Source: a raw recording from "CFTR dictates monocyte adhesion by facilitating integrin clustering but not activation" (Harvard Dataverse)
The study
The authors ask how the chloride channel CFTR, mutated in cystic fibrosis, affects monocyte adhesion and the integrins that support it. The archive holds flow-chamber recordings from three days, with or without the chemokine CCL2 and with 0, 10 or 50 uM CFTR inhibitor.

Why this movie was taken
It is one of many fields recorded to compare monocyte behaviour under flow between these conditions. Here cells had 10 uM inhibitor (compound and timing not recorded) and, judging from the folder label, no CCL2. The paper describes a chamber coated with P-selectin and ICAM-1. The image is unlabelled transmitted light with DIC-like relief, so integrins cannot be seen. Dark bands at top and bottom appear to be channel walls. Flow is inferred to run right to left; shear stress and time since perfusion began are unknown. There are 30 raw frames, 0.1 s apart (rate inferred), 0 to 2.9 s, at about 0.97 um per pixel (inferred). 'Adherence' names the assay, not each cell's behaviour. No event during the movie is recorded.

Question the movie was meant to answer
How do monocytes treated with 10 uM CFTR inhibitor, without CCL2, behave on this surface under flow during a short recording?

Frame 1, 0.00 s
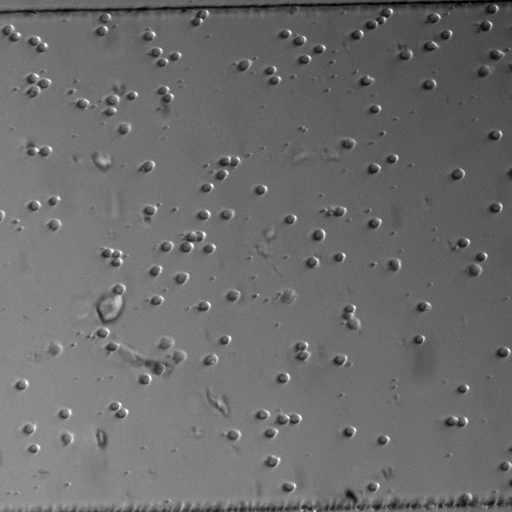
Monocytes have settled on a surface that imitates inflamed endothelium, and the question is how firmly they hold on to it under flow. In leukocytes generally, PSGL-1 binds P-selectin through bonds that form and break quickly, so the cell is slowed and rolls. The β2 integrins LFA-1 and Mac-1 can then bind ICAM-1 and stop it, but only strongly once signalling has shifted them to higher-affinity shapes and clustered them. CCL2, acting through CCR2, is one such trigger. With CCL2 apparently absent here, arrest would depend on selectin tethering, basal integrin activity, or signalling through PSGL-1 itself. The inhibitor asks whether CFTR-dependent chloride transport influences that machinery; one field cannot answer this without its untreated counterpart.

At this moment about 130 cells occupy the surface, many singly and others in pairs or small groups, which could reflect capture beside cells already attached or simply aggregation. Most are compact and round, without obvious spreading or a leading edge, as expected of rolling or recently arrested cells. A few larger, grainier cells may be another type or in poor condition, and the tiny particles are probably platelets or fragments. A still image cannot separate rolling from arrest; displacement will.

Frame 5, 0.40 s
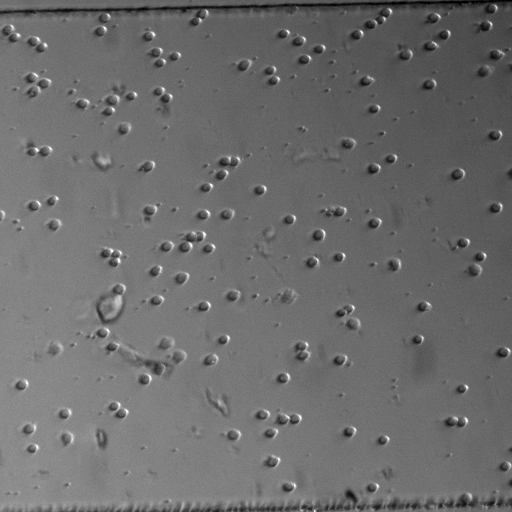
Displacement now separates two behaviours: a subset of monocytes is rolling slowly while most hold position. The movers, mainly small, smooth, round cells, typically creep about 1 µm downstream, roughly 2 µm/s. Neighbours and surface particles stay fixed, so this is not drift of the field. PSGL-1–P-selectin bonds breaking at the cell's trailing edge as new ones form ahead would let drag move the cell without carrying it away. Partly activated LFA-1 on ICAM-1 may help hold the speed down, as it does in slowly rolling neutrophils (PMC9025114).

The largest shift is in a three-cell cluster beyond the centre, where the middle cell slips about 5 µm downstream past its neighbour, nearly 4 µm of it in the first 0.2 s, then slows to about 1 µm/s. Probably a few tethers, or contact with the neighbour, gave way before new bonds caught it. The downstream member of a pair nearer the upper wall also gains between 4 and 5 µm, half of it in a single step after 0.3 s, while its partner moves about 1 µm.

The still cells may be integrin-arrested, pausing between steps or nonspecifically stuck; 0.4 s cannot distinguish these.

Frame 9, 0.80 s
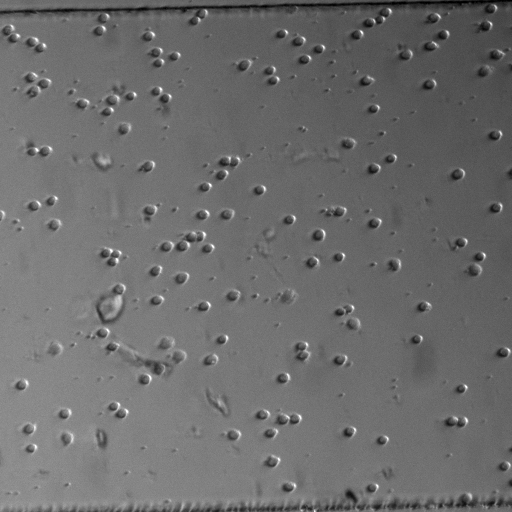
The rolling subset keeps creeping downstream, and individual cells now show different rhythms. Below a pair in the central-left group, one monocyte creeps only about 0.5 µm in the first 0.2 s, then gains nearly 2 µm, over 1 µm of it between 0.6 and 0.7 s. The lowest cell of a nearby trio does the same, almost still until 0.6 s and then advancing about 1.4 µm by 0.8 s. By contrast, a lone cell in the lower half of the channel advances evenly over about 1.5 µm. Pause-and-step motion fits rolling on few bonds, where losing one load-bearing PSGL-1–P-selectin tether frees the cell until the next catches. Smoother motion probably means more bonds share the load, though patchy coating could also produce the difference.

The cell that slipped in the three-cell cluster now moves only about 1 µm, which supports recapture. Many cells, including the larger grainy ones, show no clear displacement, and I see no rolling cell detach or fresh capture. Tethering therefore persists under the inhibitor, but this does not show that integrin activation is intact or impaired; stable cells could still be pausing.

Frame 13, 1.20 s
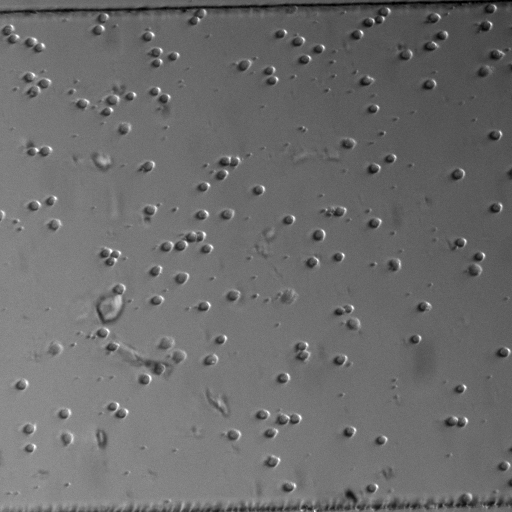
The rolling monocytes keep creeping downstream on what are probably transient selectin bonds, and none visibly converts to firm arrest. The lowest cell of the trio now advances without a clear pause, about 1.6 µm in 0.4 s, while the two cells above it move only 0.4-0.9 µm. Its smoother motion suggests several bonds now share the load. It also shows that cells in contact can carry separate loads on their own tethers, so this trio is not behaving as a rigid aggregate.

The cell that stepped earlier now moves only about 1.5 µm without another clear jump, so pausing and stepping may be a passing state rather than a property of that cell. Isolated small, round cells farther upstream also shift about 1 µm, making crowding unnecessary for rolling.

The larger, grainy cells and many others stay put. Their longer immobility makes brief pauses less likely, but β2-integrin arrest and nonspecific sticking remain indistinguishable. I see no detachment or new capture.

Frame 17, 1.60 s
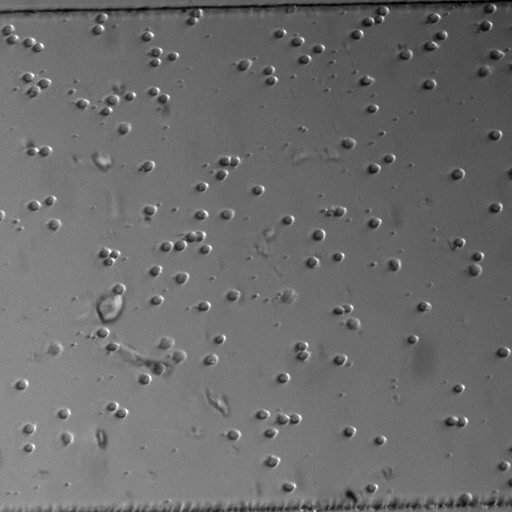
The monocytes still divide into slow rollers and cells that hold, and the rollers are shifting speed individually, as expected if each depends on its own few selectin bonds. The clearest example is an isolated, small, round cell in the lower right-hand part of the channel: it creeps at first, then covers about 2.5 µm of its 3 µm advance in the last 0.2 s. With no neighbour to push or release it, loss of a load-bearing tether is the likelier cause.

Both cells of a pair beside the upper wall advance, the upstream one about 2.5 µm and its partner about 2 µm, more than half of that in one step after 1.5 s. Flow should be slower that close to a side wall, so their relatively fast rolling probably reflects fewer bonds or sparser coating rather than greater drag. In the trio, the lowest cell moves about 1.7 µm, mostly between 1.3 and 1.5 s, its average pace unchanged.

Most cells, including the large grainy ones, stay put, and I see no detachment or fresh capture.

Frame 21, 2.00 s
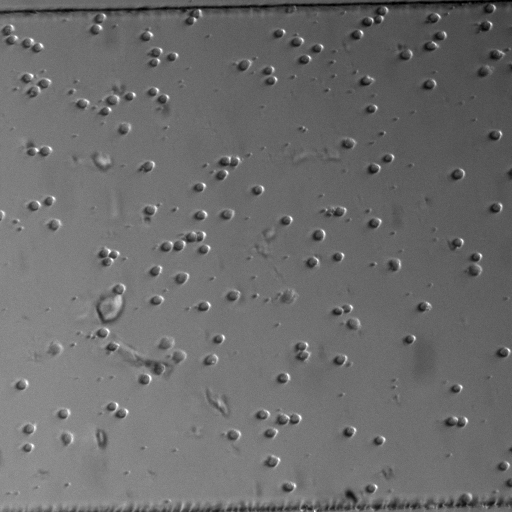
The rollers keep creeping on short-lived, probably selectin-mediated, bonds, mostly without sudden slips. Two isolated small, round cells in the lower right-hand part of the channel advance about 2.7 and 2.2 µm. The one that surged earlier slows over this interval from about 10 to 5 µm/s, so its acceleration was probably brief tether loss followed by recapture rather than the start of detachment; the other gains speed gently. A similar lone cell near the centre-left gains about 2.6 µm, or roughly 6 µm/s. A cell near the upper wall that had crept less than 1 µm since the start now moves over 1 µm, so some apparent holders are pausing or very slow rollers.

Near the upstream edge, a small monocyte moves about 2 µm while the larger, grainy cell beside it stays fixed. The larger cell should feel more drag, so its immobility suggests stronger or more extensive attachment. That could be integrin-mediated or nonspecific, and it may not be a healthy monocyte at all.

The trio's lowest cell again moves about 1.6 µm, still without arresting. I see no clear capture or detachment; tethering remains stable over this interval, while inhibitor effects on integrin activation remain untested here.

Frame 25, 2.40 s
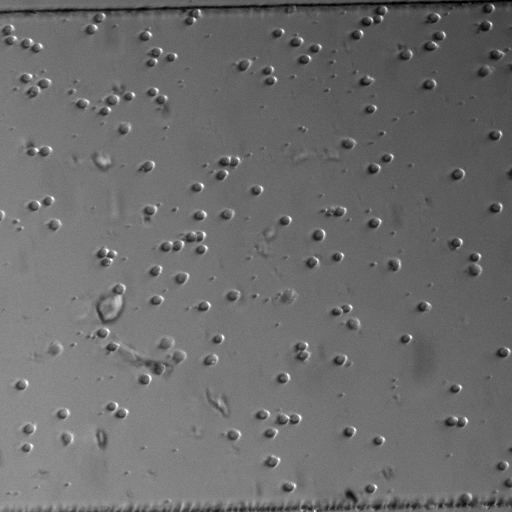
Selectin-like rolling continues, and the monocytes still draw on their own separate bonds, even when they touch. In the compact trio just above the large, irregular body, the two upper cells advance about 1.7 µm, most of it after 2.2 s, while the lowest, until now the fastest of the three, moves about 1 µm. The group therefore changes shape instead of sliding as a raft, so its cells adhere weakly to each other or pivot around a better-anchored neighbour.

Near the upper wall on the downstream side, the lower cell of a pair gains about 4.5 µm, 3.5 µm of it in 0.2 s, then slows again, while its partner moves only about 1 µm. Closely spaced cells should feel similar flow, so differences in PSGL-1 tether number or local coating are likelier causes, though shielding may contribute.

A lone cell in the lower right-hand part advances about 3.3 µm, averaging 8 µm/s, in a second surge after 2.2 s, without being lost, which again favours rapid tether replacement. Most other cells, including the grainy ones, hold. I see no arrest of a clear roller, capture or detachment.

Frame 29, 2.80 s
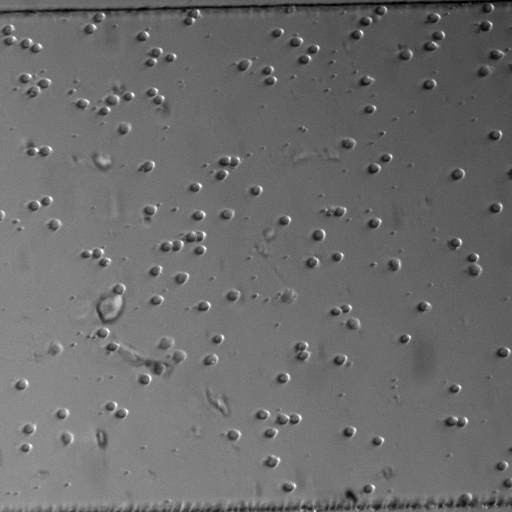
Two abrupt bond failures now interrupt the slow rolling. In the compact trio above the large irregular body, the small upstream cell breaks free and passes its upper neighbour between about 2.6 and 2.8 s, a jump of roughly 23 µm, or under two cell diameters. At 2.7 s it is fainter at its old site as a ghost appears ahead, consistent with one fast jump during exposure. The overtaken neighbour speeds up at the same time, moving about 3 µm in 0.2 s, perhaps pushed by contact or exposed to more drag. The lowest cell moves under 2 µm, so cell-to-cell adhesion did not hold the group together. The jumper is sharp again at 2.8 s, suggesting recapture, probably by new selectin tethers or contact with its neighbour, though whether it holds is unknown.

Beside the upper wall, the small cell of a triplet is caught leaving at 2.8 s: only a faint ghost remains at its old site, and the cell just downstream moves nearly 1 µm. Whether that jump ends in recapture or loss is not yet visible. Tethering was therefore precarious for some cells. Most others creep or hold; without a control, these failures cannot be attributed to the inhibitor.

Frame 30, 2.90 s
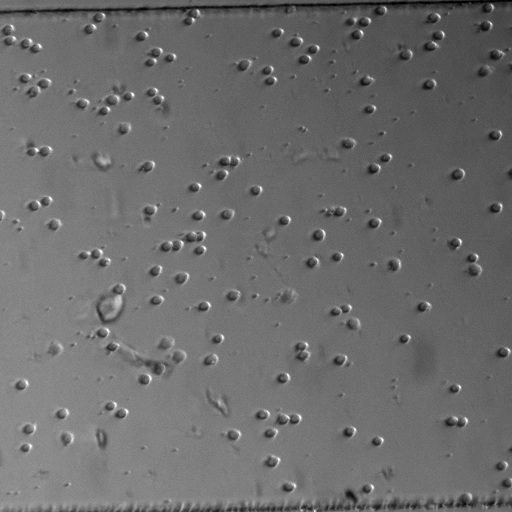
The two abrupt failures now look like slips that ended in recapture. In the trio above the large irregular body, the jumper remains attached and creeps another 2-3 µm in 0.1 s, while its upper neighbour moves about 1.4 µm and the lowest cell under 0.5 µm. New tethers probably caught the jumper but have not stopped it.

Beside the upper wall, a small cell now sits just downstream of the neighbour it would have had to overtake, about 25 µm from the site the triplet's small cell was leaving at 2.8 s. Its matching size and sharp image make it most likely the same cell, caught again within about 0.1 s; a fresh arrival is possible but needs a coincidence.

Elsewhere rollers advance about 1 µm at most, and the majority hold. Over 2.9 s, cells under inhibitor still tether, roll slowly and recover from slips, as P-selectin bonds would allow, perhaps aided by basal LFA-1 binding to ICAM-1. I saw no clear roller arrest. Whether integrin-dependent adhesion is weakened requires the untreated and CCL2 fields.

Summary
The surface pairs P-selectin, whose fast-breaking bonds with PSGL-1 let cells roll, with ICAM-1, which activated β2 integrins bind firmly. From 0 to 2.9 s, about 130 attached cells fell into two behaviours. Roughly 50, about 40%, moved downstream by more than 1.5 µm; the rest shifted less than 1 µm. Rollers typically advanced 4-11 µm overall (median 7 µm), about 1-4 µm/s; the fastest lone cell covered 14 µm. Their rhythm ranged from even creep to pauses and steps, probably reflecting how many bonds shared the load. Rolling was commoner in the quarter of the channel nearest the upper wall (22 of 39 tracked cells, against 25 of 83 elsewhere; a cut chosen after looking), so coating or flow may be uneven. A 5 µm slip by 0.4 s in the three-cell cluster was followed by slower motion. Late in the movie, two cells jumped about 25 µm. The trio's jumper clearly reattached. Near the upper wall, the small cell seen leaving at 2.8 s most likely reattached by 2.9 s. A few rollers slowed below about 1 µm/s and two near-still cells began to roll, but no roller clearly arrested.

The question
Partly. With 10 µM inhibitor and apparently no CCL2, cells remain attached in large numbers. About 40% roll slowly, 60% hold, and occasional slips end in probable recapture. The 0.00, 0.80, 1.60, 2.40 and 2.90 s frames show the rolling; the frames from 2.6 to 2.9 s show the jumps. Selectin-like tethering therefore works under these conditions, though LFA-1 on ICAM-1 can also slow rolling (PMC9025114, neutrophils). Sibling fields of that day, judged over 2.1 s, show no clear inhibitor effect: 32% roll here, 78% in another 10 µM field, 47% and 52% in two untreated fields and 48% at 50 µM, with median speeds of 2-3 µm/s throughout. Fields differ as much as conditions. In one CCL2 field without inhibitor only about 5% of over 300 cells roll, so the surface permits near-complete holding when the chemokine is present. Inhibited CCL2 fields at matched shear and perfusion time would test the integrin step. Nor can 2.9 s separate integrin arrest from very slow rolling or nonspecific sticking.

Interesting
1. Both large jumpers started in contact with neighbours, overtook one and settled just downstream of it, and both overtaken cells sped up as they were passed. Contact may shield a cell until it emerges into faster flow, and the neighbour or its wake may aid recapture. Low confidence with two cases; test by comparing jump rates of grouped and isolated cells, with and without blocking PSGL-1 or L-selectin.

2. The cell below the central-left pair slowed as it reached a nearly stationary downstream neighbour, moving only about 0.7 µm from 2.4 to 2.9 s. Physical blocking could mimic integrin arrest in a count of adherent cells. Fairly confident of the slowing, less of its cause; test with longer tracks, β2-blocking antibody and isolated cells only.

3. Rollers were smaller than holders (median apparent diameter 14.6 against 16.6 µm among 60 isolated cells), although larger cells should feel greater drag. This could reflect different subsets, activation or dying cells. Confident of the association in this field; test by measuring size against speed with CD14/CD16, viability and active-integrin labels, then EDTA release.

